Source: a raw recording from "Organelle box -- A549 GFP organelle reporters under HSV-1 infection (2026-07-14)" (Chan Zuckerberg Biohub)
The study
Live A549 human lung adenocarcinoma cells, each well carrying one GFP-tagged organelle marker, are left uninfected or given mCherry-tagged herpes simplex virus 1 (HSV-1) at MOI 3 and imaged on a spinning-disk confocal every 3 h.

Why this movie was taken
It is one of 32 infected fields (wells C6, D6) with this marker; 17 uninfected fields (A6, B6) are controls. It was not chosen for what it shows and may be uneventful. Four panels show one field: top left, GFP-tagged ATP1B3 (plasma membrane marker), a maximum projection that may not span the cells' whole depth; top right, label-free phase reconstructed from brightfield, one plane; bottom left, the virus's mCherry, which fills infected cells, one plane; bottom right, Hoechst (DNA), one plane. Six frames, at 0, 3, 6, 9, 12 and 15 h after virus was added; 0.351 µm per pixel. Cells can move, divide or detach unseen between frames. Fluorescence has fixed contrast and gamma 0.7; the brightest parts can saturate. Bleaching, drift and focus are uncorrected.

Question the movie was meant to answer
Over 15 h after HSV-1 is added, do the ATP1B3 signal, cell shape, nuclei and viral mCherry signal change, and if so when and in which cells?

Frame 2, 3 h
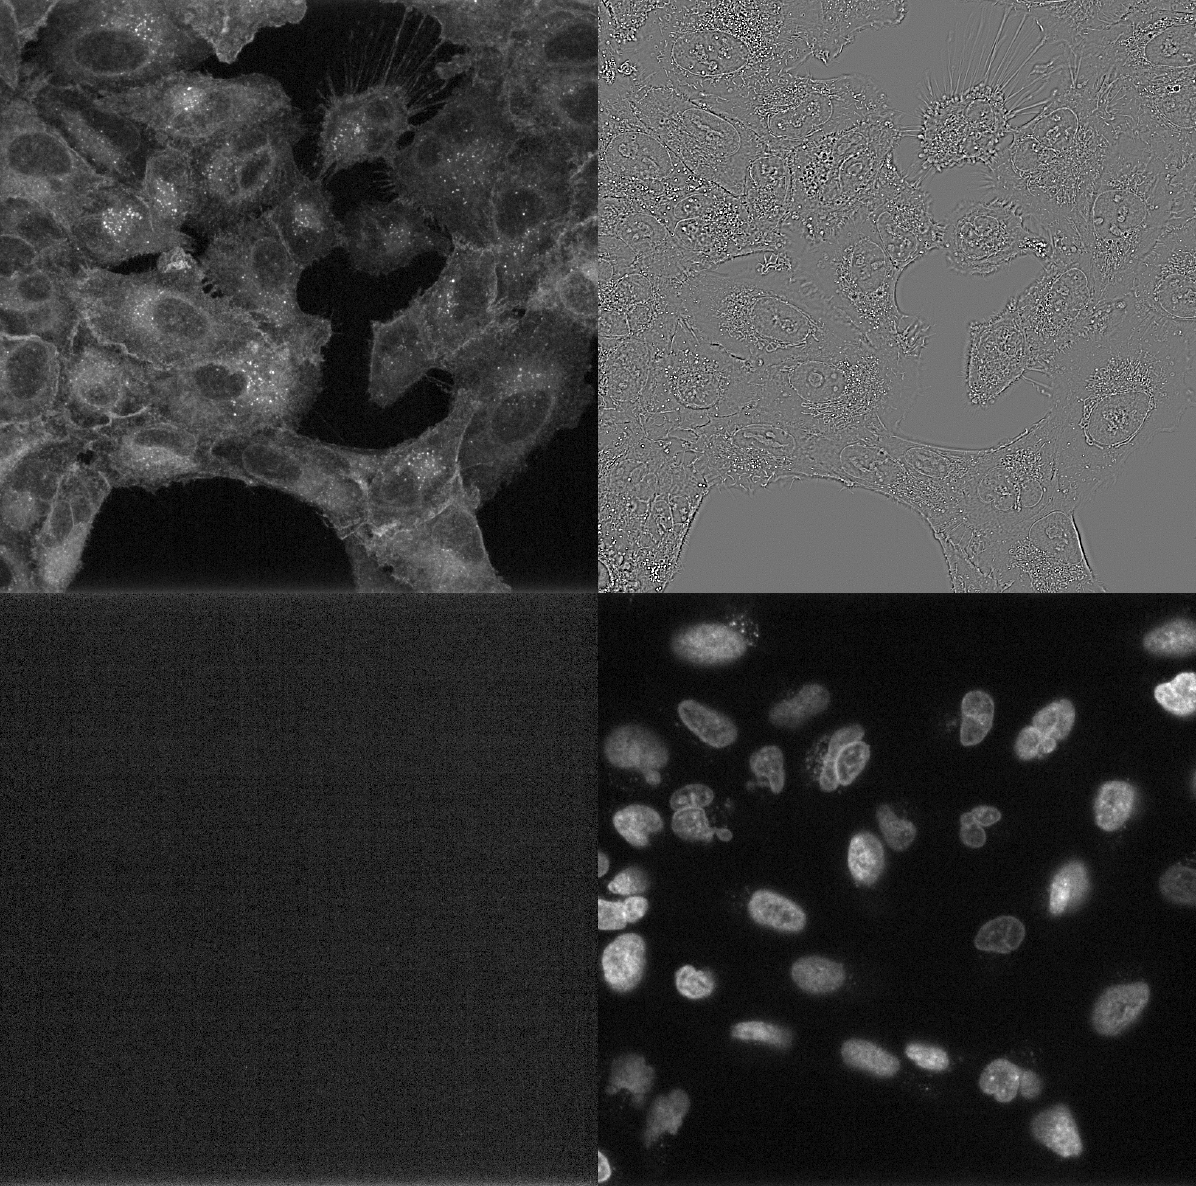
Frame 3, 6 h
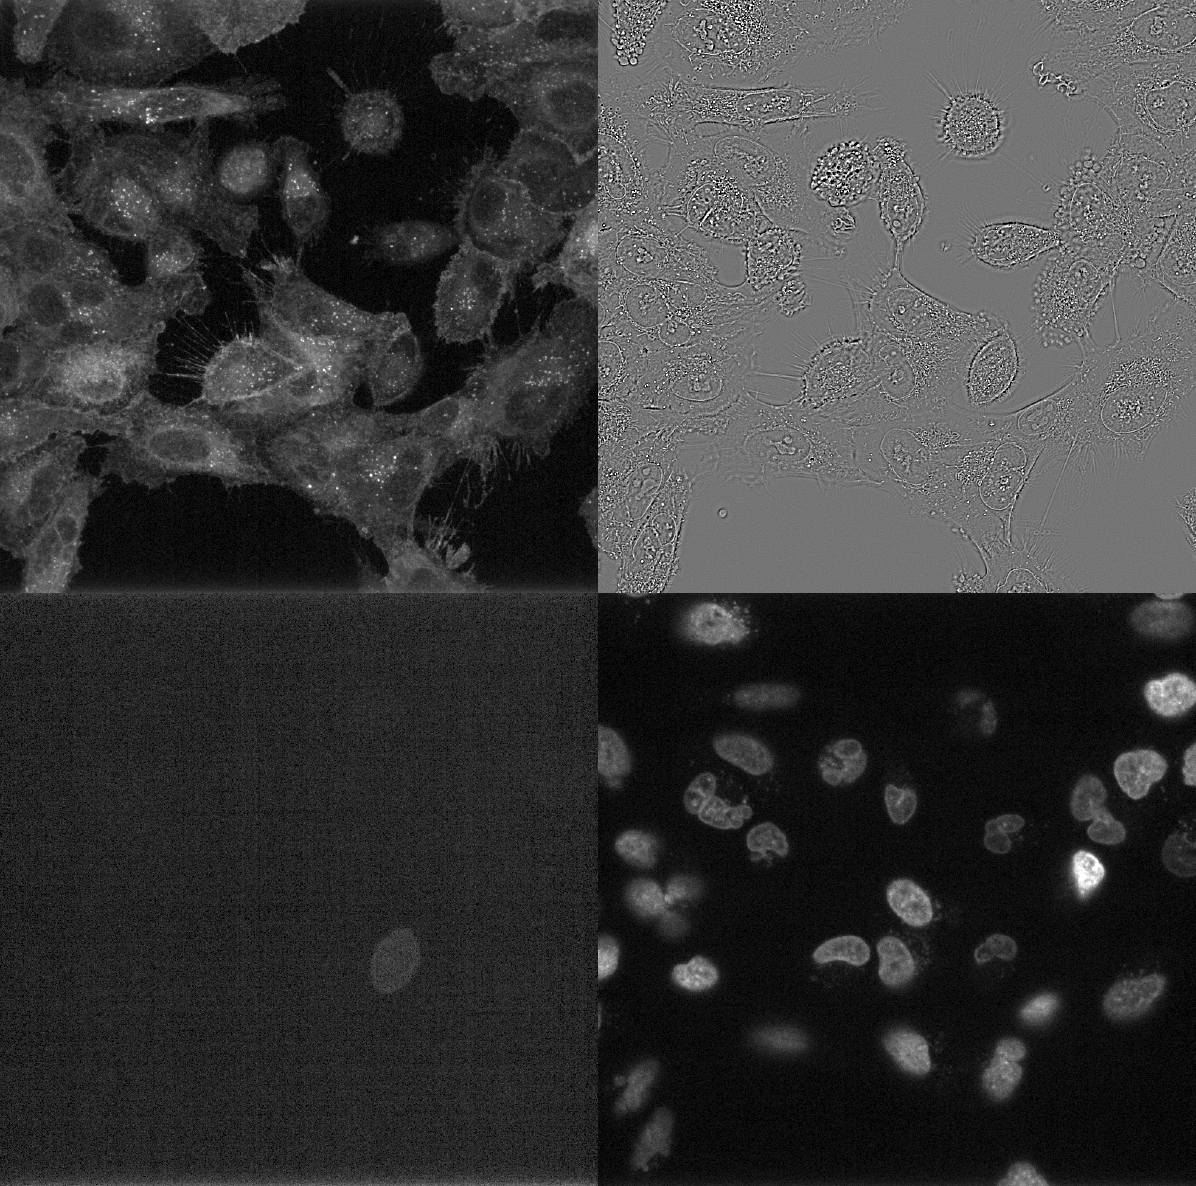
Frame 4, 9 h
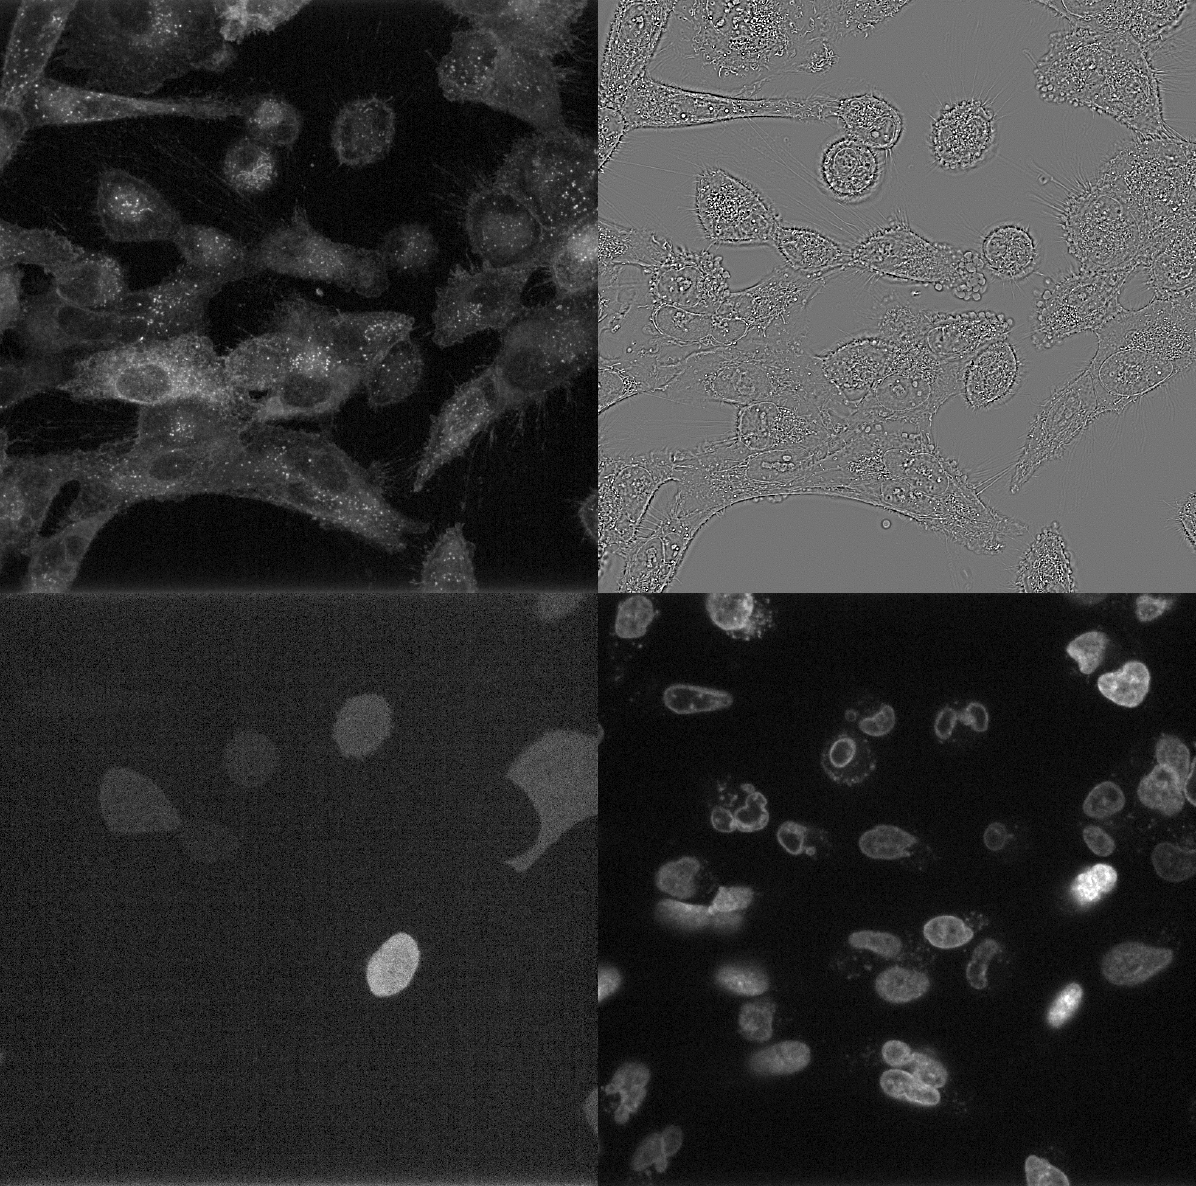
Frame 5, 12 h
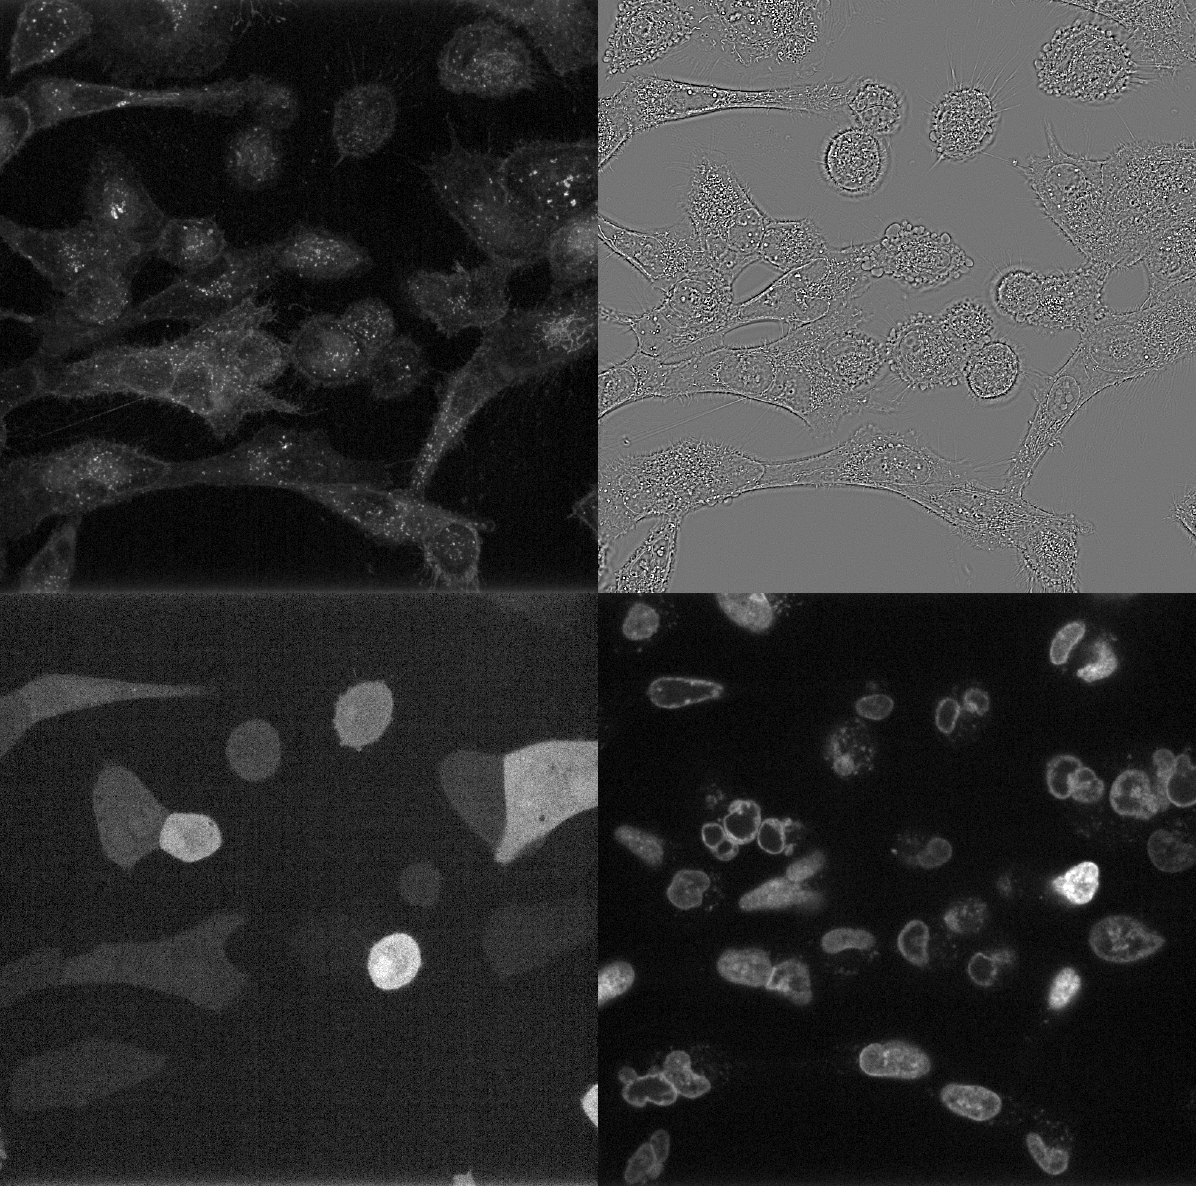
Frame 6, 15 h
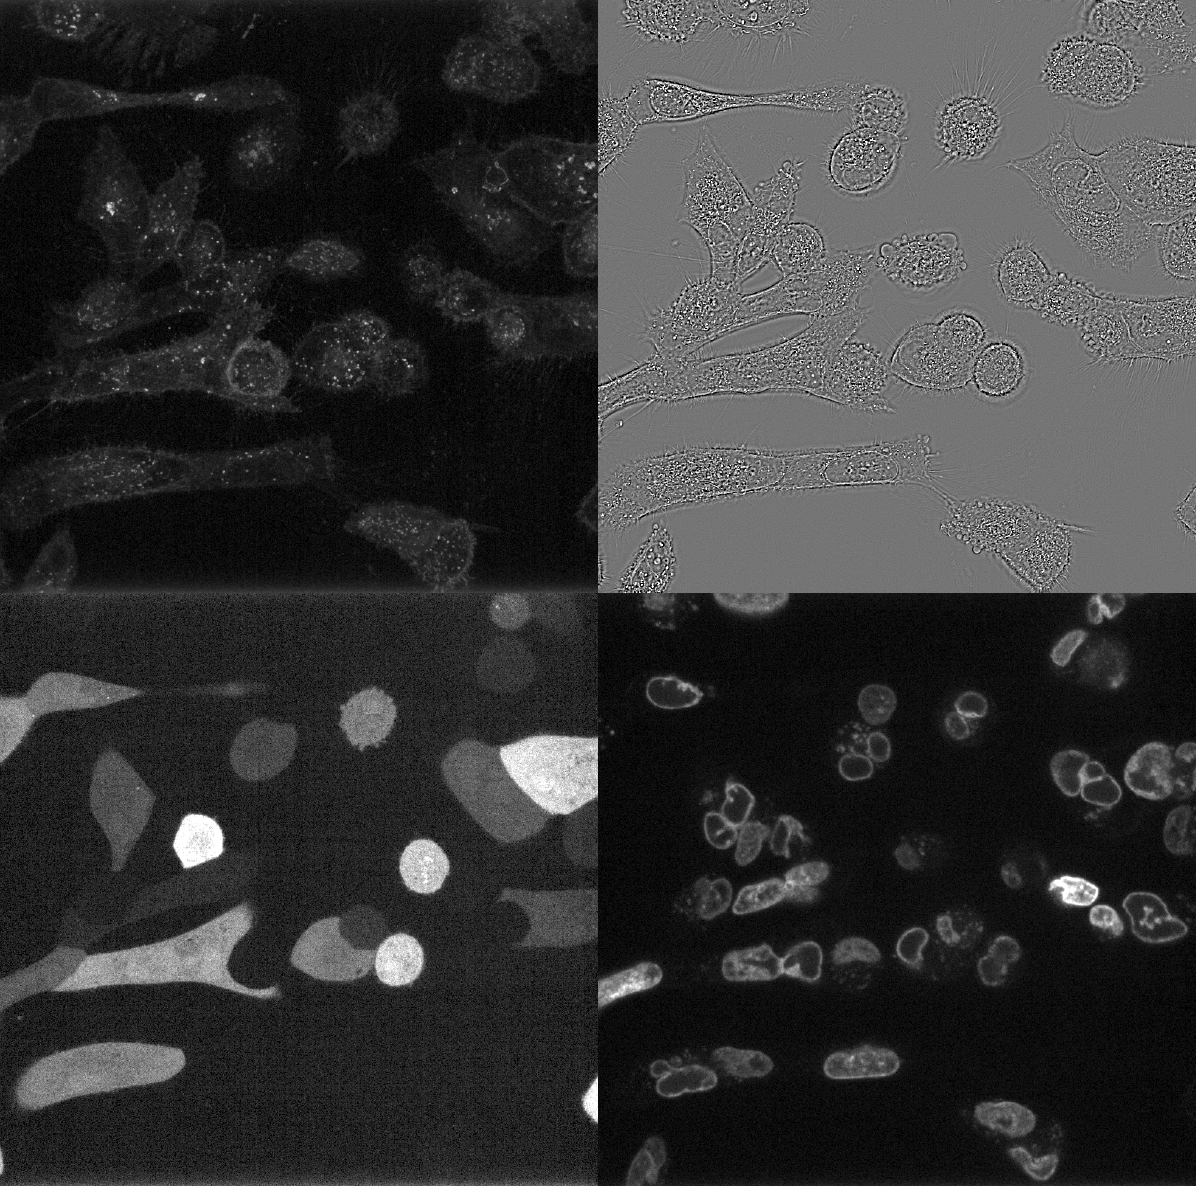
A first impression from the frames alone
ATP1B3 falls early across the whole sheet, before most cells express viral reporter and as much in negative as in positive cells. Seen and measured in the notes: ATP1B3 per area of cell is down about 43% at 6 h, when only one cell is clearly mCherry-positive, and 76% at 15 h. Uninfected fields lose 11–22% and 22–29% over the same times, and two other infected fields fall 77–78%. At 9 h negative cells had lost as much as positive ones, so the loss does not track detectable reporter cell by cell. Known: incoming HSV-1 particles carry vhs, an mRNA nuclease that acts without new viral synthesis, so failed replacement of a turning-over pump subunit is one candidate. Other possibilities are promoter or mRNA sensitivity of the tagged construct, active endocytosis and degradation, a signal from infected neighbours, or slow infections below reporter detection. If endogenous pump falls too, cell volume and ion balance could change before the cell visibly commits to lytic infection.

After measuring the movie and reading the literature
Tagged sodium-pump subunit fades before viral reporter appears
In four fields of lung cells given HSV-1, a green-tagged part of the sodium pump was already well below uninfected cells at 6 h, when only 25 of 135 cells measured showed the virus's red reporter; the red cells had faded somewhat further than the rest at 6 and 9 h, but not later, and the cause was not tested.

No experiment here tests cause: other markers, virus mutants, a cycloheximide chase and endogenous staining are all absent. What follows separates what is seen from what is inferred.

The first reader saw the tagged sodium-pump subunit ATP1B3 fade before most cells showed viral reporter, and thought that negative cells lost as much as positive ones. The first half holds in the 4 infected fields measured; the second does not hold at 6 and 9 h.

In the main field ATP1B3 per cell area falls to 0.60 at 6 h and about 0.25 at 15 h. Two other infected fields give 0.57 and 0.62, then 0.27; two uninfected fields end at 0.69. A fourth infected field agrees by per-cell measurement. Control loss shows that bleaching or crowding explains part. Shrinking footprint should concentrate signal, so shape is an unlikely main cause, but a maximum projection cannot measure total protein. At 6 h only 25 of 135 cells pass the reporter threshold. Because reporter is one plane, some faint cells may be missed.

At 6 h 25 positives hold 0.43, 110 negatives 0.58 and 87 control cells 0.80; at 9 h 71 positives hold 0.39 and 74 negatives 0.46. Positives are lower in 4 of 4 fields (p=0.008 and 0.0015). In 26 tracked cells later reporter onset goes with more ATP1B3 at 6 h (rho 0.59).

Other measurements go against close tracking. The gap is gone by 12-15 h, when 18 remaining negatives are as low as positives. Onset order is not significant at 9 h. Correlation within single fields at 6 h is significant in 2 of 4. Loss rates do not differ, and 2 of 3 tracked cells that never turn red still fall to about 0.2. The simplest joint reading, an inference, is that loss begins before the reporter and runs at a similar rate, earlier in some cells. By 15 h 120 of 138 cells are positive, so most early negatives were probably infected; their DNA looks it by 9 h but not at 6 h.

Host shutoff is my preferred cause, at about 55%: vhs removes about 30% of cellular mRNA per hour in fibroblasts, and the corrected half-life of about 8 h is plausible for an unreplaced membrane protein. Against it, few of 400 tagged proteins responded in the nearest study. Active removal (20%) and a sheet-wide effect (17%) remain open; a relatively bright reporter-negative group in one field speaks mildly against the latter, but those cells started bright and have marginated DNA.

The archive has no paper. I found no printed report of ATP1B3 falling in HSV-1 infection; proteomic tables may hold it.

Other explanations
1. Active virus-driven endocytosis and degradation (for example a pUL56/NEDD4-type route), about 20%, alone or added to shutoff. For: decay quickens after 6 h; bright internal puncta and blobs late; few tagged proteins fell in a check. Against: puncta share changes little (0.11 to 0.13 in the main field, 0.10 to 0.16 in two others). Untested. 
2. Sheet-wide inoculum, medium or paracrine effect independent of each cell's infection, about 17%. For: strict negatives low at 6 h, equal loss rates, negatives at 15 h as low as positives, significant correlation with reporter in only 2 of 4 fields at 6 h. Against: positives lower in 4 of 4 fields at 6-9 h, onset order in 26 cells, the bright C6_15 group. Whether controls were mock-inoculated is not recorded. 
3. Bleaching, focus, projection or geometry as the main cause, about 8%. Controls lose about 30% per area, so this and crowding explain part. Footprint in the main field shrinks from 0.80 to 0.39, which should raise signal per area; three mask thresholds agree. Different light dose or focus between wells cannot be excluded. 
4. Promoter or construct sensitivity rather than pump biology: untestable here; compatible with shutoff.

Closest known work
PMC5676043 (passages read), Drayman 2017: nearest. 400 endogenously YFP-tagged host proteins tracked in single HSV-1-infected H1299 cells; 4 responded, SUMO2 falling from about 2 h. Same: live tagged host protein against a viral reporter. Differs: MOI 0.5, 12 h; ATP1B3 not named in the passages found. Left as new: the time course of tagged ATP1B3 and its lead over the reporter in A549. 
PMC7925104 (passages read): HSV-1 host shutoff at RNA level, tegument vhs active early. Same proposed mechanism; differs: RNA, fibroblasts. 
PMC7539533 (passages read): temporal and plasma-membrane proteomics in HaCaT, MOI 10, nearly 7,000 proteins. Passages do not name ATP1B3; its tables may contain it and were not readable. 
PMC13644772 (passages read): pUL56 removes voltage-gated channels in neurons; no pump statement found. 
PMC5671993 (passages read): mCherry HSV-1 at MOI 5, onset varies by more than 3 h between cells. Same: staggered reporter. Differs: Vero, no host protein. 
PMC8283768 (passages read): in A549 the ER form of Na,K-ATPase beta falls about 50% in 1 h of cycloheximide; surface form degrades markedly more slowly under normal than high CO2. beta1 studied, no virus.

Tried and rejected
Three mask thresholds gave the same decline. An adaptive mask was dropped because confluent controls leave no background. Full-length tracking gave 26 infected cells, only 2 in the main field; tracks were not tested field by field, and 3 of 24 control tracks crossed the reporter threshold at some frame, so weak onsets can be false. The link test found no rate difference between negative and positive cells, although it separates infected from control cells up to 12 h (not 12-15 h, n=11, p=0.18). Reporter edges between neighbours are sharp, but rings can still include part of a neighbour. 
PROJECTION AND SAMPLING: the maximum projection does not sum depth and may clip tall rounded cells, so it cannot give total protein; 8-bit gamma grey levels are coarse when dim; 0.12% of main-field GFP pixels saturate at 0 h, which would slightly understate loss. mCherry and Hoechst are one plane, so a faintly red cell outside that plane could be called negative; this could inflate the reporter-negative count and explain some late negatives. Positive cells that round up may differ in ring signal for shape alone.

